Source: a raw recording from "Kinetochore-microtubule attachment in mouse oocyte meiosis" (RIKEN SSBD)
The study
The authors ask how the stability of kinetochore-microtubule attachments is controlled in space and time during meiosis I in mouse oocytes, including the roles of Aurora B/C kinase and PP2A-B56 phosphatase.

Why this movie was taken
It is one of several similar live confocal recordings of oocytes, labelled by folder as the first 5 h of meiosis I; the archive also holds faster recordings from later stages. The record does not state its individual purpose. Left panel: Hec1-mEGFP (green, outer kinetochore) and tdTomato-CENP-C (magenta, inner kinetochore), a maximum projection of 17 planes 1.5 µm apart, so depth is lost. Right panel: transmitted light, middle plane only. Field 27 µm, 0.060 µm per pixel. There are 16 frames about 19.5 min apart, 0 to 292.1 min; 8 are missing and black. The stage at time 0 is not recorded. No treatment is stated; "Nuf" in the file name is unexplained. Images are smoothed, gamma 0.8, with fixed contrast per channel, so a weak channel can show mostly background. Bleaching is uncorrected. Whole-field jumps are probably re-centring.

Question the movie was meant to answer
Not stated for this file; presumably, where are the inner and outer kinetochore markers over this period, and do their arrangement, spacing or brightness change?

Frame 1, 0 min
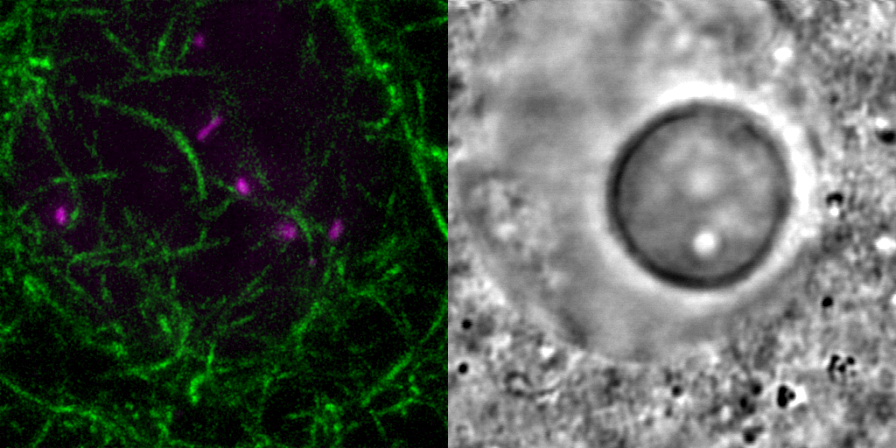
This is a mouse oocyte still in prophase I arrest or only just leaving it: the nucleus (germinal vesicle) is intact, a smooth, organelle-poor sphere about 20 µm across, set in granular cytoplasm and holding a large, compact nucleolus of about 11 µm.

Mouse oocytes carry 20 bivalents. After nuclear envelope breakdown, a spindle self-organises around them, and the outer kinetochore protein Hec1, part of the Ndc80 complex, couples kinetochores to microtubules. Early attachments must stay unstable enough to correct errors, then stabilise. Aurora B/C destabilises them by phosphorylation, and PP2A-B56 opposes it. This recording can show when Hec1 joins the inner kinetochore and how the two markers then arrange.

At present they are apart. CENP-C marks about six centromeric foci, too few for 40 separate centromeres, so most are probably clustered, several lying over or beside the nucleolus; one is stretched into a rod of nearly 2 µm. None carries a clear Hec1 focus. Hec1 instead decorates curved filaments, densest around the nucleus; those crossing it may lie above or below in the projection. They are probably cytoplasmic microtubules bound by expressed Ndc80 components ("Nuf" may mean Nuf2), although protein self-assembly is possible. The envelope apparently keeps Hec1 from the centromeres.

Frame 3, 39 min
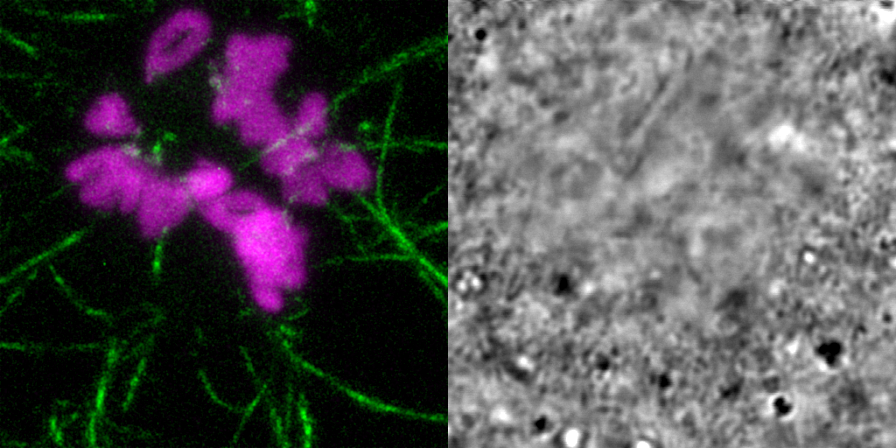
The oocyte has resumed meiosis: the nuclear envelope and nucleolus have broken down, and the chromatin has condensed into chromosomes. The smooth nuclear sphere is gone, leaving only a less granular zone. There the chromosomes form a loose group about 18 µm across with a central gap; one is a distinct ring, typical of a bivalent held by crossovers. Cdk1 activation probably drove these changes.

The signal listed as CENP-C now fills whole chromosome bodies. At 0 min the nucleus showed only foci and a faint diffuse nucleoplasmic signal, without the chromatin pattern that a histone marker would have given. Excess CENP-C from the nucleoplasm has therefore probably bound the condensed chromatin generally, although a separate chromatin marker cannot be ruled out.

Hec1 now has access to the chromosomes, and faint patches lie along several of their edges. These are probably kinetochores beginning to load it, which would fit exclusion by the envelope earlier, but no paired foci are resolved. Most Hec1 stays on long peripheral filaments, some reaching the chromosomes. No bipolar spindle outline is visible, so attachment cannot be inferred.

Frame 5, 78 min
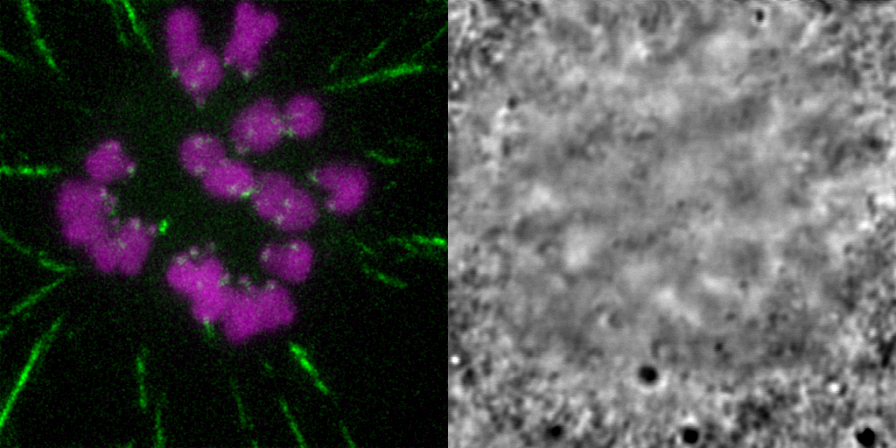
Kinetochores are now loading Hec1 more clearly: small foci, several in close groups, sit on the edges and tips of many chromosomes, some on small protrusions that also carry the CENP-C-channel signal. This supports the earlier reading of the faint patches as early kinetochores. Mouse chromosomes have their centromeres near one end, so foci at the tips fit.

The chromosomes have also become shorter, rounder and more separate, as condensin-driven compaction would produce. They surround a chromosome-poor centre, and many foci on the outer clusters face inward. In mouse oocytes at this stage, a central microtubule mass often pushes chromosomes outward; the faint Hec1 haze there might reflect one, but no microtubule marker shows it.

Hec1 filaments no longer cross the chromosomes and now radiate outside a wider organelle-poor zone. They may have been disassembled or displaced, perhaps releasing some Hec1 to kinetochores. One bright Hec1 speck between chromosomes is probably a filament remnant. There is no plate or bipolar alignment yet.

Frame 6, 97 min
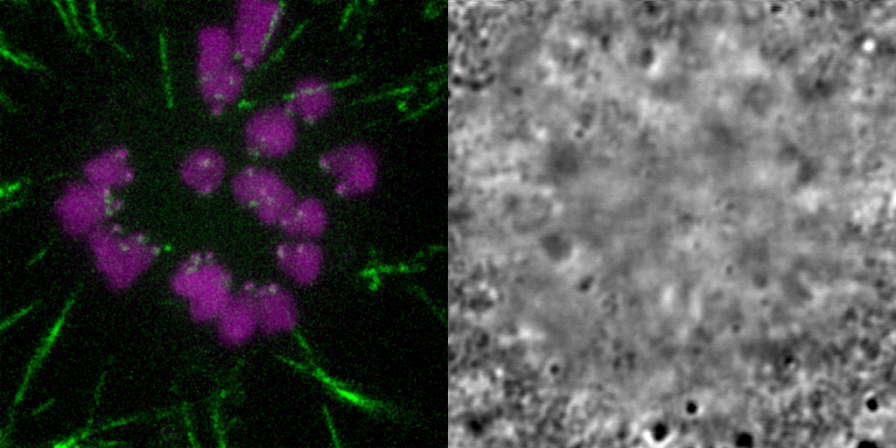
The bivalents keep the same ring-like arrangement, so this looks like a slow prometaphase stage in which chromosomes compact and sort locally before aligning. The chain of touching chromosomes near the centre has loosened, leaving one rounded body on its own.

A C-shaped chromosome, probably a single bivalent, keeps both centromeric tips facing inward. Bioriented homologous kinetochores would be pulled apart toward opposite poles, so this one is probably not yet under bipolar tension. Its tips now stand out in the CENP-C channel as small knobs with faint Hec1, which makes real centromeric CENP-C on top of the chromatin signal more plausible.

Hec1 at kinetochores is not clearly brighter, so loading may have slowed, although bleaching or focus could hide an increase. Hec1 filaments remain mostly peripheral, but one now overlaps an outer chromosome, so their clearance from the chromosomes was not permanent. The projection cannot show whether they touch. There is still no plate or visible spindle axis.

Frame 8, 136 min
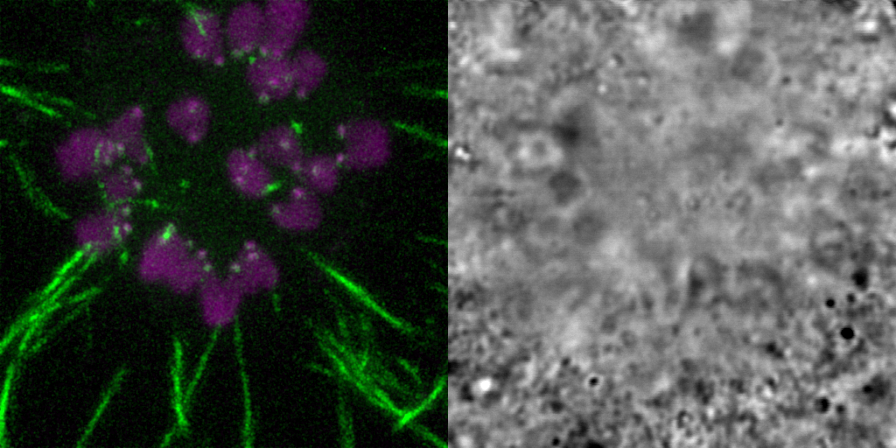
The bivalents are still in a prometaphase ring, but centromeres now seem to be tugged or pushed individually. In the cluster that was most compact, bodies have partly separated, one has tapered toward a CENP-C-bright tip, and several foci project into the central space. Microtubule or motor forces on kinetochores could do this, although chromosome rotation in the projection could look similar. The isolated body is more teardrop-shaped, and its two centromeric foci are about 2.0 µm apart against 1.6 µm at 97 min; tilt alone could give so small a change, so there is no clear gain in tension across it.

Hec1 filaments have thickened into peripheral bundles, some ending at the chromosomes. Short Hec1 rods have also appeared inside the ring, several beside kinetochores. They may be Hec1-coated microtubule segments or self-assembled Hec1; their brightness should not be counted as kinetochore loading. The foci themselves show no convincing rise in Hec1. The weaker chromatin signal may be bleaching. There is still no plate or clear spindle axis.

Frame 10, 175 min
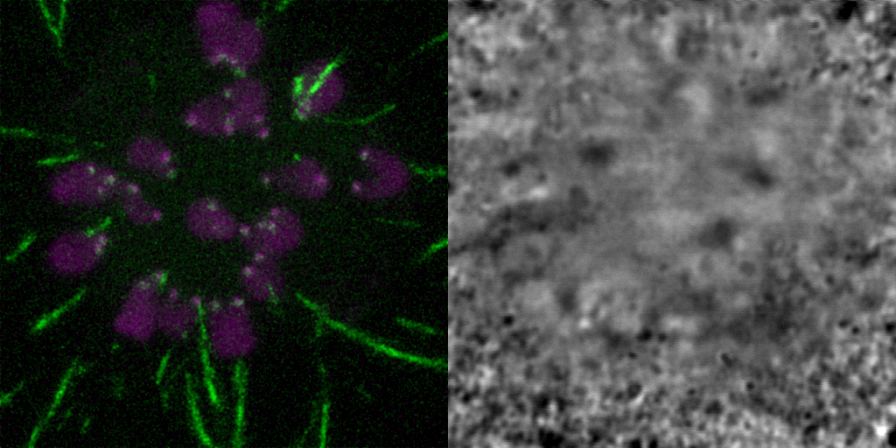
Most bivalents have sorted into a clearer radial arrangement, with arms outward and centromeres toward the organelle-poor interior. Around the rim, CENP-C/Hec1 foci sit on the inner faces of bulky, rounded bodies, including the C-shaped bivalent, mostly 1-2 µm apart. This resembles the prometaphase belt known in mouse oocytes, where chromosomes move along the surface of a still-round spindle to its future equator [PMC12457643]. A central microtubule mass is therefore more plausible, and a faint Hec1 haze persists there.

The forming spindle may already have two sides. Faint patches and streaks in the CENP-C channel, with no kinetochore foci, lie beyond the chromosomes on two opposite flanks about 20 µm apart. They could be gathering microtubule-organising centres picking up this marker, but their identity is unproven.

A few inner bivalents carry foci at opposite ends, one pair about 3 µm apart. They may be starting to stretch, but kinetochore pairs share no common axis, and paired inward foci on most others suggest that biorientation is not general.

The thick peripheral Hec1 bundles have given way to fewer, shorter rods; they may have disassembled, fragmented or moved out of view. One filament tip overlaps a centromeric focus, though the projection cannot prove attachment. Kinetochore Hec1 shows no clear increase.

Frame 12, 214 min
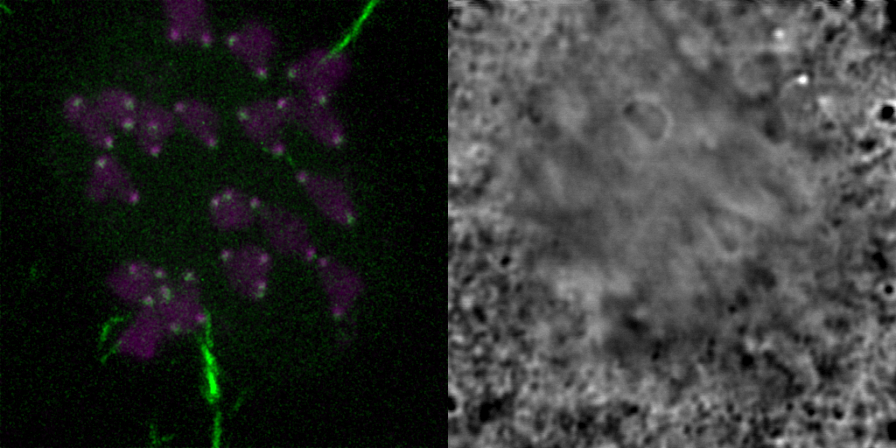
Most bivalents have now probably biorientated, the largest reorganisation since the nuclear envelope broke down. Their inward-facing centromere pairs have swung apart: CENP-C/Hec1 foci sit at opposite ends or corners of many bodies, commonly about 3 µm and in one probable pair about 4.5 µm apart. Most pairs share one diagonal axis, unlike the scattered orientations at 175 min. Homologous kinetochores are therefore probably being pulled toward opposite poles while crossovers hold the bivalents together. Fine streaks in the organelle-poor zone run along the same axis, supporting a bipolar spindle of aligned microtubules. Its poles carry no dedicated marker, but faint CENP-C-channel patches without kinetochore foci still lie on the two flanks that roughly face this axis, as pole material would.

Biorientation precedes tight alignment here: bivalents remain widely spread, without a compact plate, and one peripheral cluster still has crowded, unaligned foci. Co-orientation alone cannot show that attachments are correct or stable.

Hec1 filaments are now few; one thick remnant reaches that cluster. Kinetochore Hec1 looks more distinct, partly because the chromatin signal has faded, so new loading remains uncertain.

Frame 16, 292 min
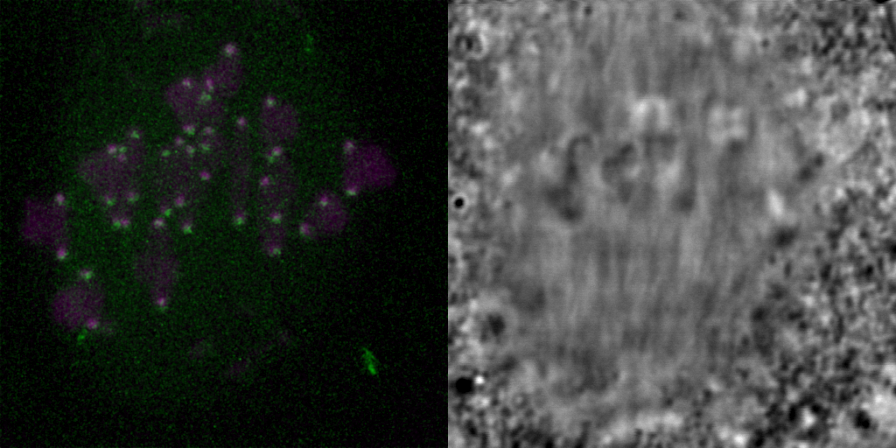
The oocyte has built a bipolar meiosis I spindle, which is now pulling on the bivalents along its axis. Parallel fibres, probably microtubule bundles, run through the organelle-poor zone, confirming the spindle suggested at 214 min. The shared kinetochore axis has swung by roughly 50° and is again parallel to them, either by spindle rotation or because the oocyte turned; the missing frames hide which. Faint CENP-C-channel patches without kinetochores lie at both ends of the fibre array, about 20 µm apart. They probably mark pole material such as microtubule-organising centres, which gather at the poles in mouse oocytes [PMC4501430], though nothing here identifies them.

Most bivalents have gathered into a broad band across the spindle, though some still lie off it, so congression is incomplete. Several inner bivalents have thinned and lengthened, with likely partner kinetochores 4-6 µm apart, as expected if crossovers resist opposing pulls. Bivalents at the spindle margin remain bulky, with foci about 2-3.3 µm apart and chromatin bulging outward, so they are probably under less tension. No separated homologue sets mark anaphase.

Hec1 filaments have nearly gone, while a diffuse Hec1 haze fills the spindle zone. Kinetochores retain Hec1, but the fading chromatin signal prevents judging new loading, and stretch alone cannot prove stable, correct attachment.

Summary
In meiosis I, the oocyte must build a spindle around its bivalents and attach homologous kinetochores to opposite poles. At 0 min the nucleus was intact, with CENP-C at a few centromeric foci and Hec1 on filaments, apparently kept off the centromeres by the envelope. By 39 min the envelope and nucleolus were gone and chromosomes had condensed. Small Hec1 foci were clear at kinetochores by 78 min. The bivalents then spent about 100 min as a loose ring while compacting and sorting. By 175 min most had arms outward and centromeres inward, probably around a central microtubule mass. By 214 min most centromere pairs had swung to opposite sides along a shared axis, probably biorienting before tight alignment. By 292 min aligned fibres revealed a bipolar spindle, and most bivalents lay in a broad band, several strongly stretched. Congression was incomplete and anaphase had not begun. Hec1 filaments, thickest in the periphery at 136 min, were almost gone.

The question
Partly answered. Position and arrangement are clear: CENP-C and Hec1 are apart at 0 min, share kinetochores from 78 min, face inward at 175 min, and lie at opposite ends of most bivalents at 214 and 292 min. Spacing between likely homologous kinetochores grows from inward pairs mostly 1-2 µm apart to about 3 µm at 214 min, then 4-6 µm in stretched bivalents at 292 min; projection makes these minimum distances and pairings uncertain. The offset between Hec1 and CENP-C within one kinetochore cannot be measured reliably. Brightness is unresolved because of bleaching, chromatin-wide signal and Hec1 filaments; no clear rise in kinetochore Hec1 was found after 78 min. Missing frames hide the transitions, and attachment stability, kinase and phosphatase roles are not tested.

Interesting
1. Hec1 filaments surround the nucleus, bundle peripherally by 136 min and nearly disappear by 292 min; sibling oocytes also lose theirs over the same 5 h. Expressed Ndc80 components may coat or bundle microtubules, or self-assemble. The change is certain, its cause is not. Tubulin co-imaging, nocodazole and lower expression would separate these; endogenous Hec1 staining would show whether filaments are natural.

2. The CENP-C channel marks foci and diffuse nucleoplasm at 0 min, whole chromosomes from 39 min, and, by 175 min, faint patches on opposite flanks that lie at both spindle ends at 292 min. Excess CENP-C probably binds chromatin after envelope breakdown; a separate histone marker is less likely because it would have shown chromatin at 0 min. The patches may be microtubule-organising centres, and would then mark two sides of the spindle before most kinetochores biorient. I am confident of the chromatin pattern, less of the patches' identity. A dose series, endogenous CENP-C staining and a pole marker would decide.

3. At 292 min, marginal bivalents stay bulky with kinetochores about 2-3.3 µm apart, while some inner ones reach nearly 6 µm. In other mouse oocytes inner bivalents stretch earlier than outer ones, and normal metaphase shows no such spatial bias [PMC12457643], so this is probably a passing late-prometaphase state; bivalent size, crossover position or tilt could contribute. Confidence is moderate. A later time point, 3D kinetochore tracking and cold-stable microtubule staining could test this.

